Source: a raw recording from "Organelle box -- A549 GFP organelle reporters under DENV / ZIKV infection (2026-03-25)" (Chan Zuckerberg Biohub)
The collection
Live A549 human lung adenocarcinoma cells, each well carrying one GFP-tagged organelle marker, were imaged in 3D every 6 hours on a spinning-disk confocal, in two uninfected wells, a Dengue-virus well and a Zika-virus well. It was made to record organelle markers and label-free cell structure over time with and without infection.
This movie: one field of well C3, to which Dengue virus was added. Left, GFP-tagged ACTB, a marker for the actin cytoskeleton, as a maximum projection that may not span the cells' whole depth. Right, label-free phase, one plane, reconstructed from brightfield. There are only 4 frames, at 0, 6, 12 and 18 h after the first; filming began a few hours after virus was added, and the dose is not given. Scale 0.353 µm per pixel. Nothing reports which cells are infected. Fluorescence is shown with gamma 0.7 and fixed contrast, and the brightest parts can saturate; bleaching, drift and focus are uncorrected. Cells can move, divide or detach unseen between frames. Fields of one well may overlap and are not independent replicates. The field was not chosen for what it shows.

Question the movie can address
What, if anything, changes in the actin reporter, cell shape and cell number over 18 h in this Dengue-virus well?

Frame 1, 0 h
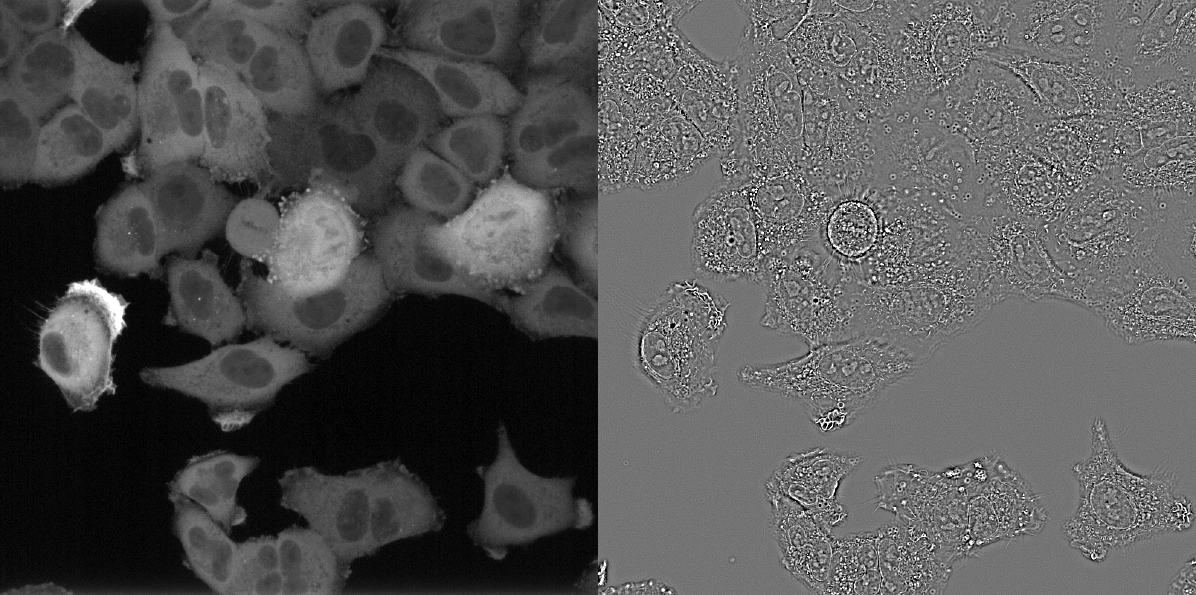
These A549 cells are in a healthy, growing and migrating state, with no obvious sign of viral damage. Actin in such cells cycles between soluble monomers and filaments: branched networks push out ruffles and lamellipodia, bundles form filopodia, and a contractile cortex sets cell shape. Here GFP-ACTB is mostly a diffuse cytoplasmic haze that leaves nuclei dark, as expected if much of it is unassembled, though projection may also hide fine fibres.

Filament-rich structures stand out at free edges. An isolated cell beside the island concentrates actin in a broad ruffle on one side and trails thin fibres on the other, probably retraction fibres, suggesting that it is polarised for crawling. A round cell within the island excludes GFP from a central bar, most likely a metaphase plate, so cells are dividing. Two very bright cells with knobbly surfaces may be thicker or express more reporter; brightness differs widely between neighbours, so it cannot identify infection.

Dengue is known to enter by endocytosis and replicate on ER membranes, typically releasing progeny about a day after entry. The experiment asks whether actin organisation, adhesion or survival shifts across that period. Open substrate around the cells leaves room for spreading and division, which must be separated from any viral effect.

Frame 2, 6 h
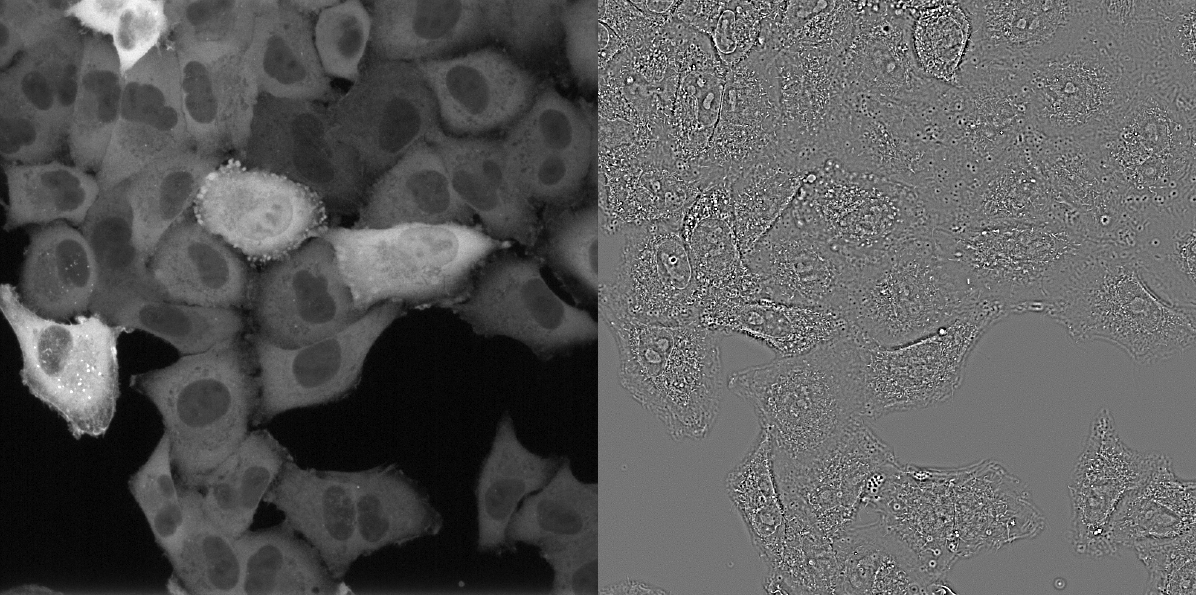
The island's cells are spreading and migrating into open substrate, and I see no clear loss of adhesion or wave of death. Cells now bridge the gap between the island and the lower cluster, while the lone cell at the lower right has gained neighbours. Crawling could explain this without many new cells. The round mitotic cell is gone; six hours is ample for division, but its daughters cannot be identified.

The bright polarised cell, matched by its brightness, has lost its broad ruffle and now touches the island. Its actin lies in a thin rim and bright cytoplasmic spots, consistent with Rac-driven protrusion subsiding on contact, though ruffles also come and go within minutes. The spots may be actin on endocytic vesicles or reporter aggregates. Fainter spots existed in other cells at 0 h, so they do not mark infection.

Of the two knobbly cells, one keeps its surface protrusions; the other has elongated and looks smoother, so that state appears changeable.

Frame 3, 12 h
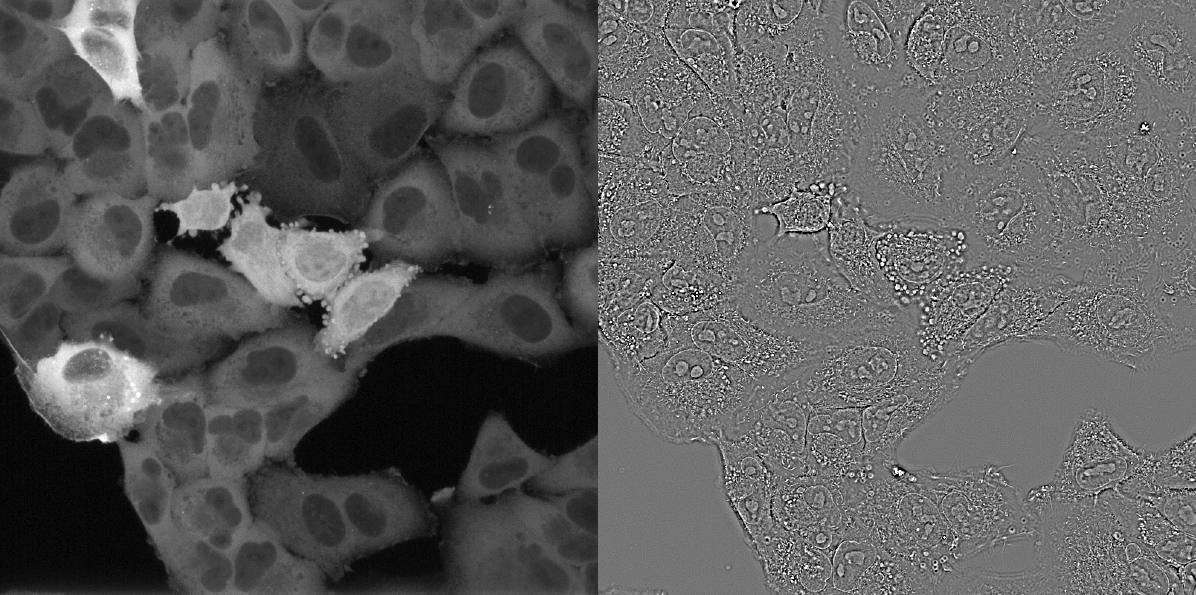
The two bright, knobbly cells have probably each divided: four smaller cells with similar GFP-ACTB brightness now occupy their place. Together the four cover about the same area as the two did at 6 h, roughly 2,000 µm², and hold nearly the same total GFP, as expected if daughters shared the mothers' cytoplasm. No mitosis was caught and unseen arrivals remain possible. All four carry rounded surface knobs, although one of the two earlier cells was smooth at 6 h, so the knobs seem to come and go within this group.

The knobs could be blebs, where membrane bulges away from a contractile actin cortex. Narrow gaps have opened around these cells, suggesting weak adhesion or contraction, and blebbing is also common as cells respread after division. The smallest might be dying, but nuclei remain visible in the group. Their nuclei hold much more GFP relative to cytoplasm than neighbours' nuclei, possibly reflecting a different reporter product.

Elsewhere cells keep diffuse GFP-ACTB and intact shapes while the island merges further with the lower cluster. Knobs were present at 0 h, and similar ones occur on bright cells in an uninfected well, so they are weak evidence for a Dengue effect.

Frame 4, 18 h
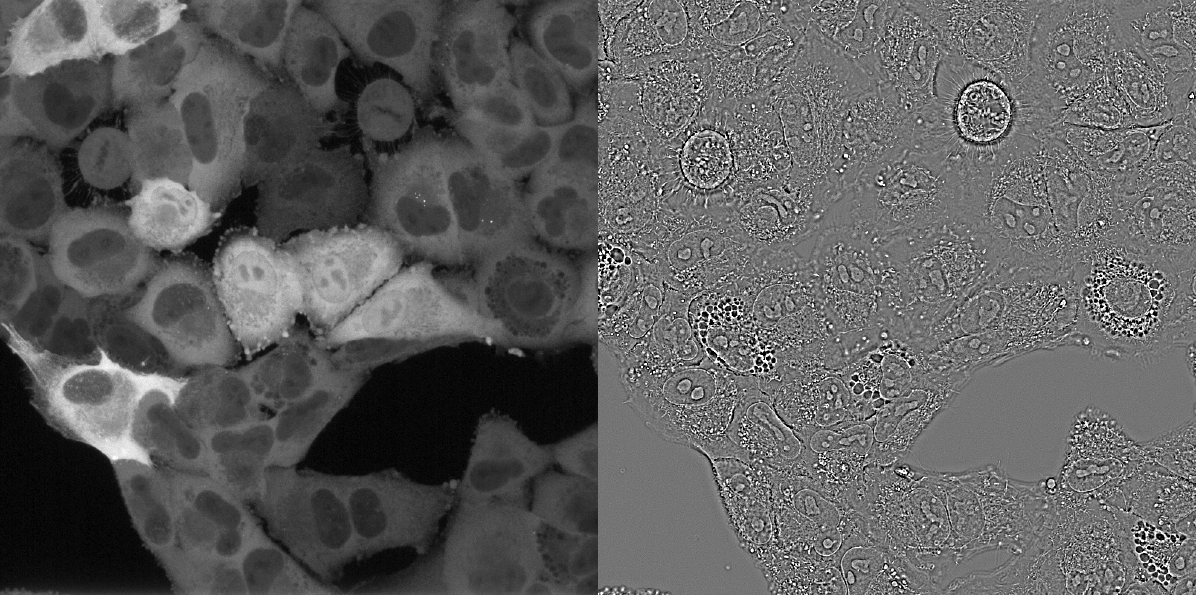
A new cell state has appeared: about five scattered cells have packed their cytoplasm with vacuoles, mostly 1.5-3 µm across and some ringing the nucleus, where no comparable cells were evident at 12 h. The vacuoles leave dark holes in GFP-ACTB. In phase they look less dense than the cytoplasm while nucleoli look denser, which favours fluid-filled compartments over lipid droplets, which are optically dense (PMC6027917), although focus can invert this contrast. Swollen ER is one possibility, since Zika is known to cause ER-derived vacuolation (PMC6971992); swollen endosomes or macropinosomes could look similar. Two uninfected fields lack such cells at this time, but of two other fields in this Dengue well one has a single such cell and one has none. This is therefore the best candidate for a Dengue effect, but unproven. These cells remain attached.

Elsewhere, two cells have rounded for mitosis, each excluding GFP from a metaphase plate and tethered by radiating retraction fibres, so proliferation continues.

The knobby cells have spread, by about half in total area, and their knobs have shrunk. The smallest, a possible dying cell at 12 h, has nearly doubled in area, with a clear nucleus and nucleoli. The brightest cell has lost most of its cytoplasmic spots and stretched between taut, concave edges, suggesting contractile tension.

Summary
Cells repeatedly rebuild actin to crawl, adhere and divide, assembling filaments at ruffles and in the cortex while much GFP-ACTB stays diffuse in the cytoplasm. At 0 h, one cell was in metaphase and a bright isolated cell carried a broad actin ruffle. By 6 h, that ruffle was gone and the cell touched the island, whose cells had spread to bridge the lower cluster. By 12 h, two bright, knobbly cells had been replaced by four smaller ones with about the same total area and GFP, probably their daughters, with prominent knobs and narrow gaps around them. By 18 h, these four had mostly spread, and the brightest cell had stretched between taut, concave edges. Two other cells were in metaphase, anchored by retraction fibres. About five scattered cells had filled their cytoplasm with vacuoles that excluded GFP-ACTB. They remained attached, and most cells kept ordinary shapes and diffuse reporter throughout.

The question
The movie answers the descriptive question partly. Actin changes were local: a ruffle subsided between 0 and 6 h, and knobs present from 0 h appeared on all four bright cells at 12 h and shrank by 18 h. I see no field-wide collapse or bundling of actin, and typical cellular GFP brightness stayed steady. The clearest change in cell structure was vacuolation in about five cells at 18 h, not evident at 12 h. Cells covered about 62% of the field at 0 h, 75% at 6 h and 82% at 12 and 18 h. Mitotic cells at 0 and 18 h show continuing proliferation, but crawling across the field edges prevents attributing the gain to division alone; two uninfected fields also filled in. No mass detachment appeared. Those two fields showed no such vacuolated cells, which makes a Dengue effect plausible, but infection is unmarked, other fields of this well had one such cell or none, and the change rests on one frame, so the cause stays open.

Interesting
1. Vacuolation struck scattered cells while neighbours looked normal. A Zika-well field also held several vacuolated cells at 18 h, with fewer, larger and less uniform vacuoles. This could reflect uneven infection, or stress unrelated to virus. The vacuoles are clear and probably fluid-filled; their cause is not known. Staining for Dengue NS3 or dsRNA, with ER, endosome and lipid markers, and imaging every 15 minutes in all wells would test this.

2. In the bright, knobbly lineage, GFP is mostly about as strong over nuclei as in cytoplasm, while neighbours' nuclei hold about half the cytoplasmic level. The brightest cell of the field still has a dark nucleus, so high expression or overlying cytoplasm alone is a poor explanation. Cleaved or altered reporter might enter nuclei. The knobs could be contractile blebs, and an uninfected bright cell gained no special fate from them: it lost similar knobs within 6 h. Optical sections, anti-GFP blots of sorted bright cells, and ROCK or myosin inhibition would help.

3. Many cells have lobed or closely paired nuclei from 0 h onward, and uninfected wells show the same, so this is unlikely to come from Dengue. It could reflect chromosomal instability or failed cytokinesis in this tumour line. I am moderately sure of the shapes, less of binucleation. DNA and membrane labels with lineage tracking would distinguish these.

